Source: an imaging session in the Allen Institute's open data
# Inhibitory cells that prefer an empty screen, and visual responses that came to depend on running

A strong visual stimulus might be expected to recruit the inhibitory neurons of visual cortex. In this mouse it turned most of them down. Among 540 inhibitory cells in the top third of a millimetre of primary visual cortex, 70% became less active as a drifting grating grew stronger, and a plain grey screen kept them active for minutes. Only 17% grew more active with contrast. That minority lay mostly deep and carried most of the information about the direction of motion.

About 41 minutes into the hour, the responses changed. Gratings that had driven these cells reliably now did almost nothing while the mouse stood still. If the mouse began to run partway through a grating, the missing response often appeared within a few tenths of a second. Running, which had merely enlarged visual responses, had become nearly a condition for having them. The cause could lie in the brain or at the eye.

## The cells and the experiment

Cortical inhibitory neurons fall into a few families. Parvalbumin (PV) cells inhibit the bodies of excitatory neurons, and somatostatin (SST) cells inhibit their dendrites. Cells that make vasoactive intestinal peptide (VIP) mainly inhibit SST cells, which inhibit them in return. The Lamp5 and Sncg families are common near the surface. Here the calcium indicator jGCaMP8s was targeted to all inhibitory neurons, so the families were seen together but cannot be told apart. Every family name attached to a result below is a guess.

The mouse, a five-month-old female, was head-fixed on a running disc and had no task. Eight planes, each 400 µm across and lying 34 to 324 µm deep, were imaged about 9.5 times a second for 63 minutes. They span roughly layer 1 to the bottom of layer 2/3. Cells that appeared in two planes were counted once.

Gratings drifted in one of eight directions for 2 seconds, separated by 1 second of grey. For 14 minutes their contrast varied from 5% to 80%, at a drift rate of one cycle per second (1 Hz). For the next 14 minutes contrast stayed at 80% and drift rate varied from 1 to 15 Hz. Six minutes of grey followed, and then both blocks ran again, giving 1,092 gratings in all. The stimulus log ran 20 seconds early and only numbered the conditions, so their timing and identity were inferred from the protocol and checked against the responses.

The mouse moved in short spurts, about 900 of them, typically lasting 1.9 seconds. No pupil or eye measurements were available. A response below means the change in fluorescence from just before the grating, as a percentage of the cell's baseline. The first six findings rest mainly on the first 35 minutes, before the responses changed.

## Contrast turns most inhibitory cells down

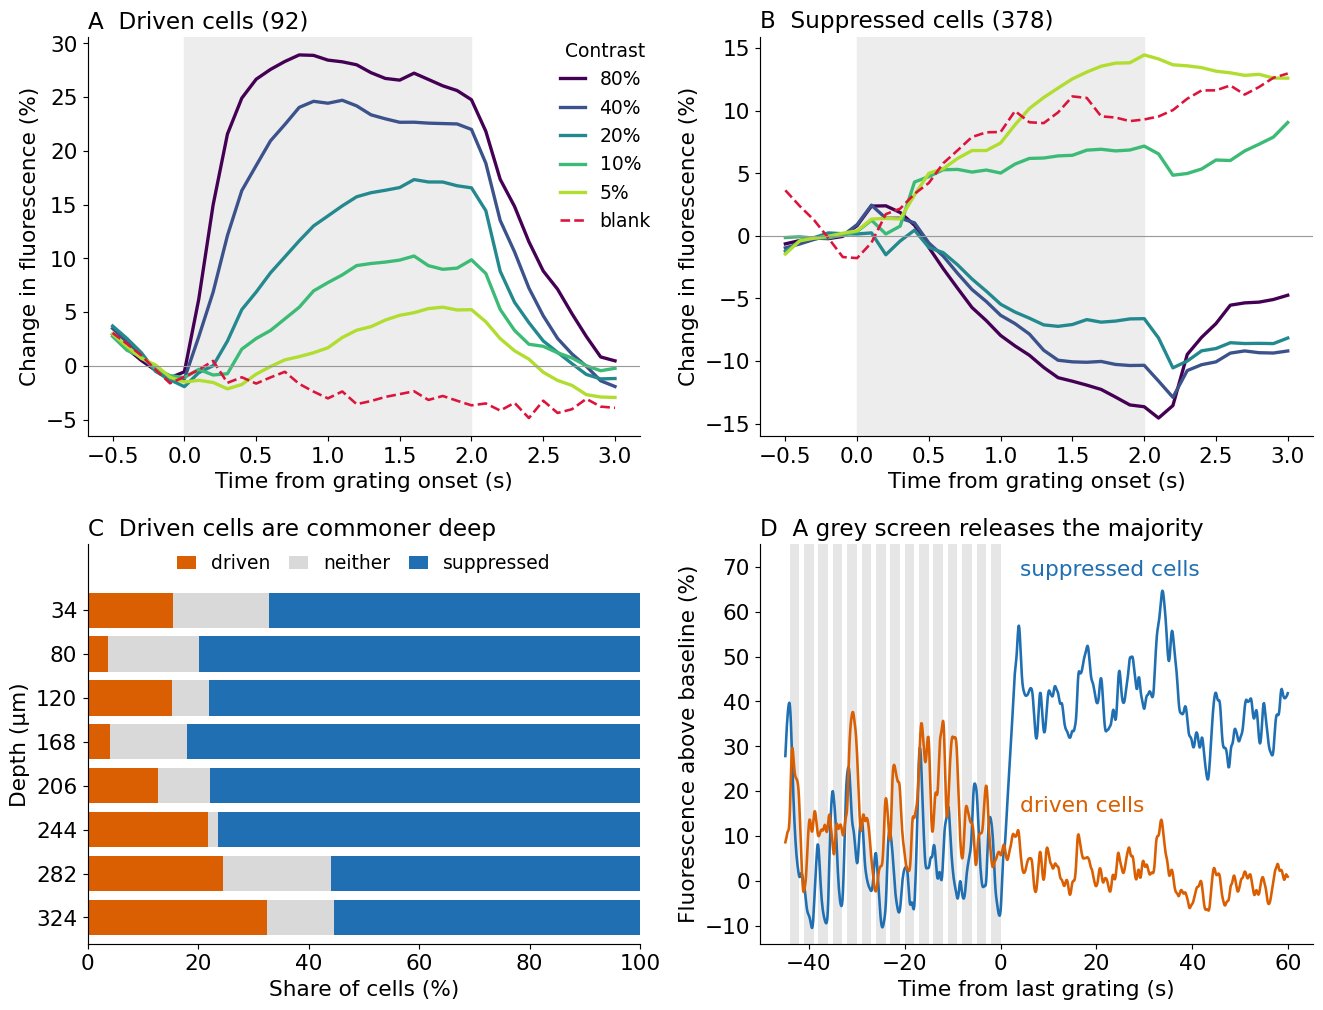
Responses fell with contrast in 378 cells and rose with contrast in 92, after allowing for running. The other 70 showed no clear trend. I call the first two groups suppressed and driven, although they are the two sides of a continuous range. The driven cells' mean response grew from about 3% at the lowest contrast to 27% at the highest (panel A). The suppressed cells went from +9% to −8%, changing sign between 10% and 20% contrast (panel B). The names describe trends: at 80% contrast, 44% of all cells fell significantly below their pre-grating level and about a quarter rose above it.

Depth shifted the balance (panel C). Driven cells made up 26% of the population at 244–324 µm, 9% at 80–206 µm and 16% in the most superficial plane. Suppressed cells were the majority at every depth.

The division was stable. When the contrast block began again, 96% of driven cells and 88% of suppressed cells kept their sign over its first seven minutes. The division also held on trials with little or no running. The mesh of inhibitory processes around the cells dimmed with contrast too, and could have contaminated them. But 346 cells remained suppressed when that background was subtracted in full, and 425 when it was not subtracted at all.

Other work with similar gratings found that high contrast suppresses VIP cells and drives SST cells (eLife 2020, PMC7591255). Sncg cells are also suppressed by gratings, as are some Lamp5 cells (Nature 2022, PMC9279161). The suppressed group probably includes all three suppressed families, with SST and PV cells among the driven group. Still, so much suppression is a surprise, because the second study, which used briefer gratings up to 60 degrees wide, found most families mainly excited, VIP cells included. The labelling here may favour some families. Alternatively, a large, sustained grating may lower activity throughout the upper layers, withdrawing the local excitation on which these cells depend.

## The majority is released by grey

When the gratings stopped, the suppressed cells climbed within a few seconds and stayed up (panel D). Their fluorescence averaged 7% above baseline in the last minute of high-contrast gratings and 39% in the first minute of grey, and 94% of them rose. They were still at 32% during the last three minutes of grey. The driven cells fell from 17% to 1%. Running does not explain the switch: on grey the suppressed cells sat at about 36% whether the mouse stood still or ran fast. The simplest reading is that these cells have a steady drive, which strong contrast opposes.

A similar climb occurred when a grating was skipped. On all eight blank trials in the first drift-rate block the suppressed cells kept rising, by 32% on average over three seconds. The usual one-second gap is thus too short for them to recover, and a train of strong gratings holds them below their grey-screen level.

Their apparent liking for faint gratings may partly be this recovery. They rose by 9% during a 5% grating, but also by 8% during the five blank trials of the same block. Yet they did register the faint grating. Its direction could be read from them on about 40% of trials, where chance is 12.5%, and on 32% early in the repeat of the block. Their rise also depended on running, reaching 14% on running trials and only 2% on nearly still ones. Both features recall VIP cells, which are excited by faint front-to-back motion, especially during running (PMC7591255).

## Excitation comes first and suppression follows

With an 80% grating at 1 Hz, the driven cells reached half their peak in 0.20 seconds. The suppressed cells needed 0.91 seconds to complete half their fall. The middle half of the driven cells reached half-peak between 0.19 and 0.32 seconds, and their order repeated across separate sets of trials (rank correlation 0.79).

Weaker gratings recruited the driven cells much later: 0.31 seconds at 40% contrast, 0.60 at 20% and 1.1 at 5%. Contrast therefore sets when this inhibition arrives as well as how much arrives. Weak excitation may take longer to build, either here or earlier in the visual pathway.

Calcium signals fall more slowly than they rise, which exaggerates the lag of suppression. In firing, the 0.7-second gap is probably only 0.15–0.5 seconds. The indicator cannot be the whole explanation, because the same cells fell in 0.46–0.48 seconds at drift rates of 4 and 8 Hz, and in about 0.6 at 15 Hz. Their small initial rise at 1 Hz may belong to the surrounding processes, since it vanished when that background was subtracted in full.

## Fast drift leaves a small, deep set of cells responding

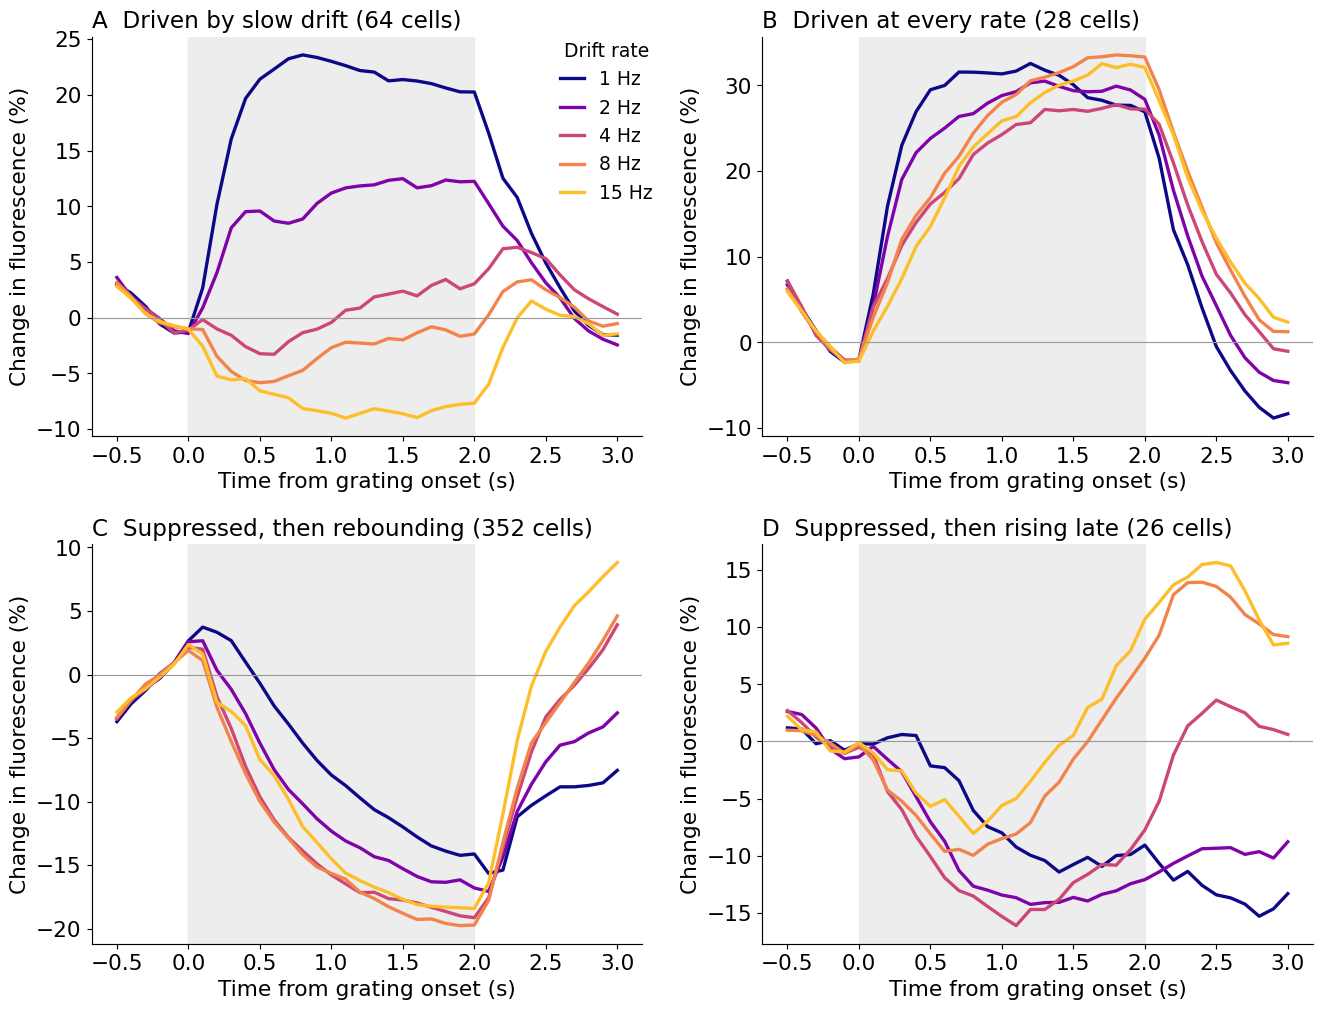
Most driven cells wanted slow motion, and 71 of the 92 responded best at 1 Hz. Faster drift separated them. In 64 cells the mean response went from +21% at 1 Hz to nothing at 4 Hz and −8% at 15 Hz (panel A). The other 28 responded at every rate, by 30% at 1 Hz and 25% at 15 Hz (panel B). All 28 lay at 206 µm or deeper. Cells picked in this way from half the trials responded just as strongly, by 24%, to 15 Hz gratings in the other half. Some 17 cells outside the driven group also rose at 15 Hz, more weakly.

Suppression, meanwhile, spread. At 1 Hz, 259 of the 540 cells fell significantly below their pre-grating level, and at 4 Hz, 421 did. Fast gratings also left a larger rebound (panel C). In the second after a grating ended, the suppressed cells rose by 5% if it had drifted at 1 Hz and by 24% if it had drifted at 15 Hz.

The driven group as a whole is therefore an unlikely source of the suppression, which deepened just as most driven cells dropped out. The 28 deep cells are better candidates. They may be SST cells, which respond well to large stimuli and send axons upward. At fast rates they built up gradually, reaching half-peak in 0.58 seconds at 15 Hz against 0.21 at 1 Hz. That would suit the excitatory synapses onto SST cells, which strengthen with repeated firing (Nature Communications 2023, PMC10630508).

Two observations count against so simple a circuit. These 28 cells rose more slowly at the very rates where suppression came sooner. And their trial-to-trial fluctuations did not consistently oppose those of the suppressed group: the correlation was weakly negative in the contrast block but +0.23 in the drift-rate block. Loss of excitation may matter as much as direct inhibition.

## A few cells reverse course in mid-stimulus

Twenty-six of the suppressed cells did something different at 8 and 15 Hz (panel D). On average they dipped for about 0.8 seconds, turned round while the grating was unchanged, and climbed past their starting level. They peaked about 0.35 seconds after it ended. Between the early and the final part of the grating they gained 14%, while the other suppressed cells lost a further 9%. Slow gratings produced no such climb. All but two of these cells lay at 168 µm or deeper.

The pattern was repeatable. Thirteen cells met the criterion on half the trials alone, and all thirteen climbed on the other half. The surrounding processes did not brighten, and the mouse did not speed up at that point in the trial. State did matter, however: the climb was 21% on running trials and 6% on nearly still ones.

My guess is that these cells receive prompt inhibition together with a slowly building excitation that needs both fast motion and an active animal. They would then be signalling that fast motion has persisted for more than a second, something a half-second stimulus would never reveal.

## The minority carries direction best, and both groups carry contrast

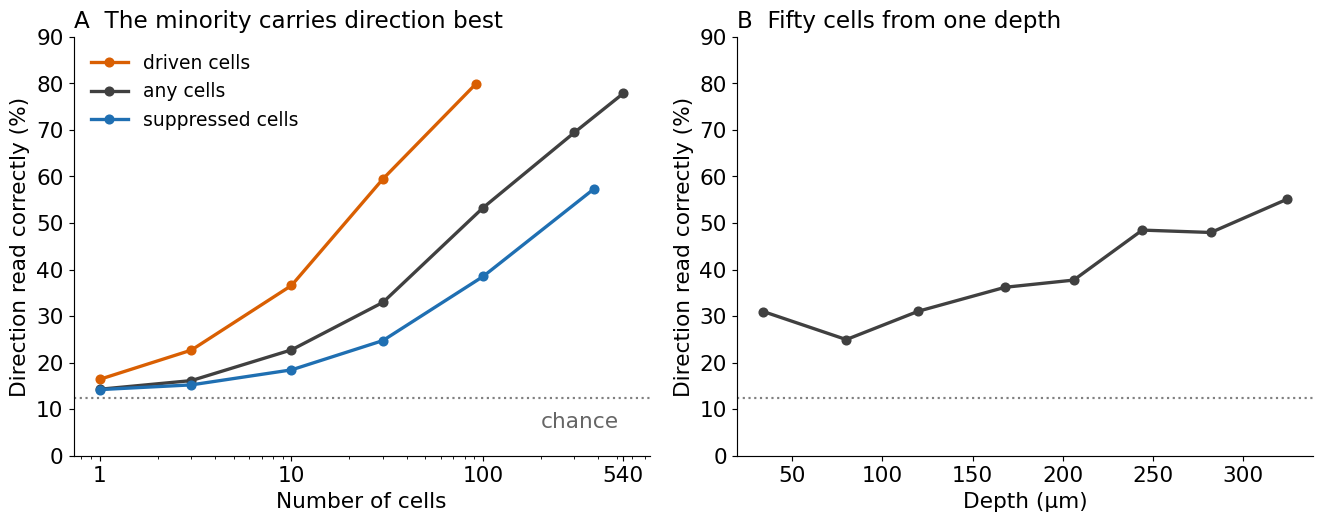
Direction affected the responses of 85% of driven cells and 27% of suppressed cells, after allowing for running. A linear readout, tested on trials it had not seen, could name which of the eight directions was shown. Across high-contrast gratings of all drift rates it was right 33% of the time with 30 random cells, 53% with 100 and 78% with all 540 (panel A).

Thirty driven cells gave 60%, slightly more than all 378 suppressed cells together (57%). The 92 driven cells gave 80%, as good as the whole population. Fifty cells from one of the three deepest planes gave 48–55%, against 25–31% from the top three (panel B). The mouse ran faster during one direction than the others, 8.0 against 5.3 cm/s, but running alone identified direction at close to chance.

Contrast was shared more evenly. Its five levels could be read with 58% accuracy from the driven group and 61% from the suppressed group, against 20% by chance. The driven cells probably inherit direction biases from the excitatory neurons that feed them. The suppressed cells seem to receive a more broadly pooled signal, which says how strong the stimulus is and less about what it is.

Running speed could also be read out: 30 cells explained 34% of its variance and all cells explained 55%. Small movements of the brain may contribute to those two figures.

## Late in the hour, visual responses depended on running

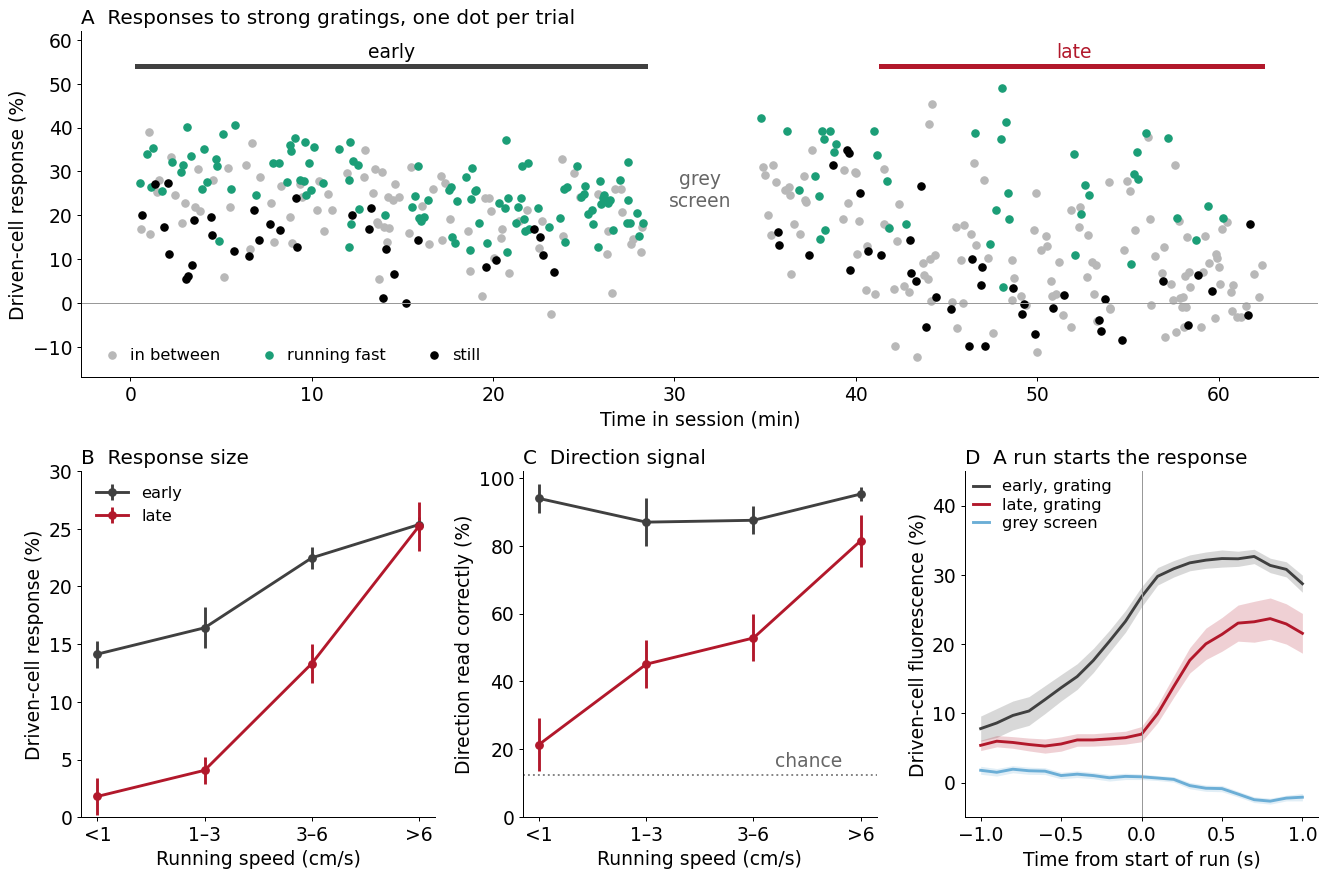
During the first 28 minutes, running acted like a volume control. Strong gratings (40–80% contrast, 1–2 Hz) raised the driven cells by 14% when the mouse was still, below 1 cm/s, and by 25% when it ran faster than 6 cm/s. Direction could be read almost perfectly in either state, 94% and 95% of the time. Running is known to raise inhibitory activity during visual stimulation (eLife 2016, PMC5030095). Here the gratings also prompted running, lifting mean speed from 3.6 to 6.3 cm/s.

The relationship changed in the middle of a block, at about 41 minutes (panel A). From then on, the response on still trials was 2%, indistinguishable from zero, while on fast-running trials it remained 25% (panel B). These figures rest on 28 and 27 trials. Direction readout fell to 21% on still trials but reached 81% on fast ones (panel C). Other readouts managed up to 38% on still trials, so a trace of the signal probably survived. Overall, 48% of late strong gratings evoked less than a third of the usual response, compared with 6% of early ones.

The clearest evidence comes from 33 late trials on which the mouse set off about a second into a grating (panel D). Until that moment the driven cells had risen by less than 1%. They then rose by 15% on average over the next half second or so, although about four runs in ten brought little response. On comparable early trials they had already risen by 15% before the mouse moved. Movement alone was not enough. Starting a run lowered these cells by 2% on the grey screen, and raised them by only 3% during faint gratings late in the session.

The suppressed cells also stopped responding at rest. Fast running brought back most of their suppression by 4–15 Hz gratings, to −11% against −15% earlier. It did not restore their fall during slow gratings, when their response was +1% against −7%. That fall had already weakened in the minutes after the grey period, while the driven cells were still responding normally, so a second change may have been under way.

Fading of the indicator or loss of focus cannot explain responses that come back at full size during fast running. The cells were on average no dimmer and no noisier than before. The loss occurred throughout the depth of the tissue, and it held for gratings of identical contrast and drift rate.

Either the cortex stopped admitting visual input at rest, as it might in drowsiness, or the input stopped arriving. I lean to the second, and suspect that the mouse was letting its eyelid close between runs. It was hardly asleep: although slower, it still moved 55% of the time, against 60% earlier. The cells cannot settle the matter. During late stillness the suppressed group sat about 23% above baseline, higher than its 12% when still between early gratings but short of its 36% on the grey screen. Either cause could produce that partial release, and without a view of the eye both remain guesses.

## What this session suggests

In this one mouse, visual input redistributed inhibition in the upper cortex. An empty screen favoured a large population spread through every depth. Strong gratings favoured a smaller, deeper and more selective one, and fast gratings narrowed that to about one cell in twenty. If the majority includes many VIP cells, the arrangement would keep the cortex sensitive when there is little to see and restrain it when the input is strong. Testing that requires the cells' molecular identities and a recording of their excitatory neighbours. The last 21 minutes add a caution: what looks like a powerful effect of running on cortex may sometimes begin at the eye.

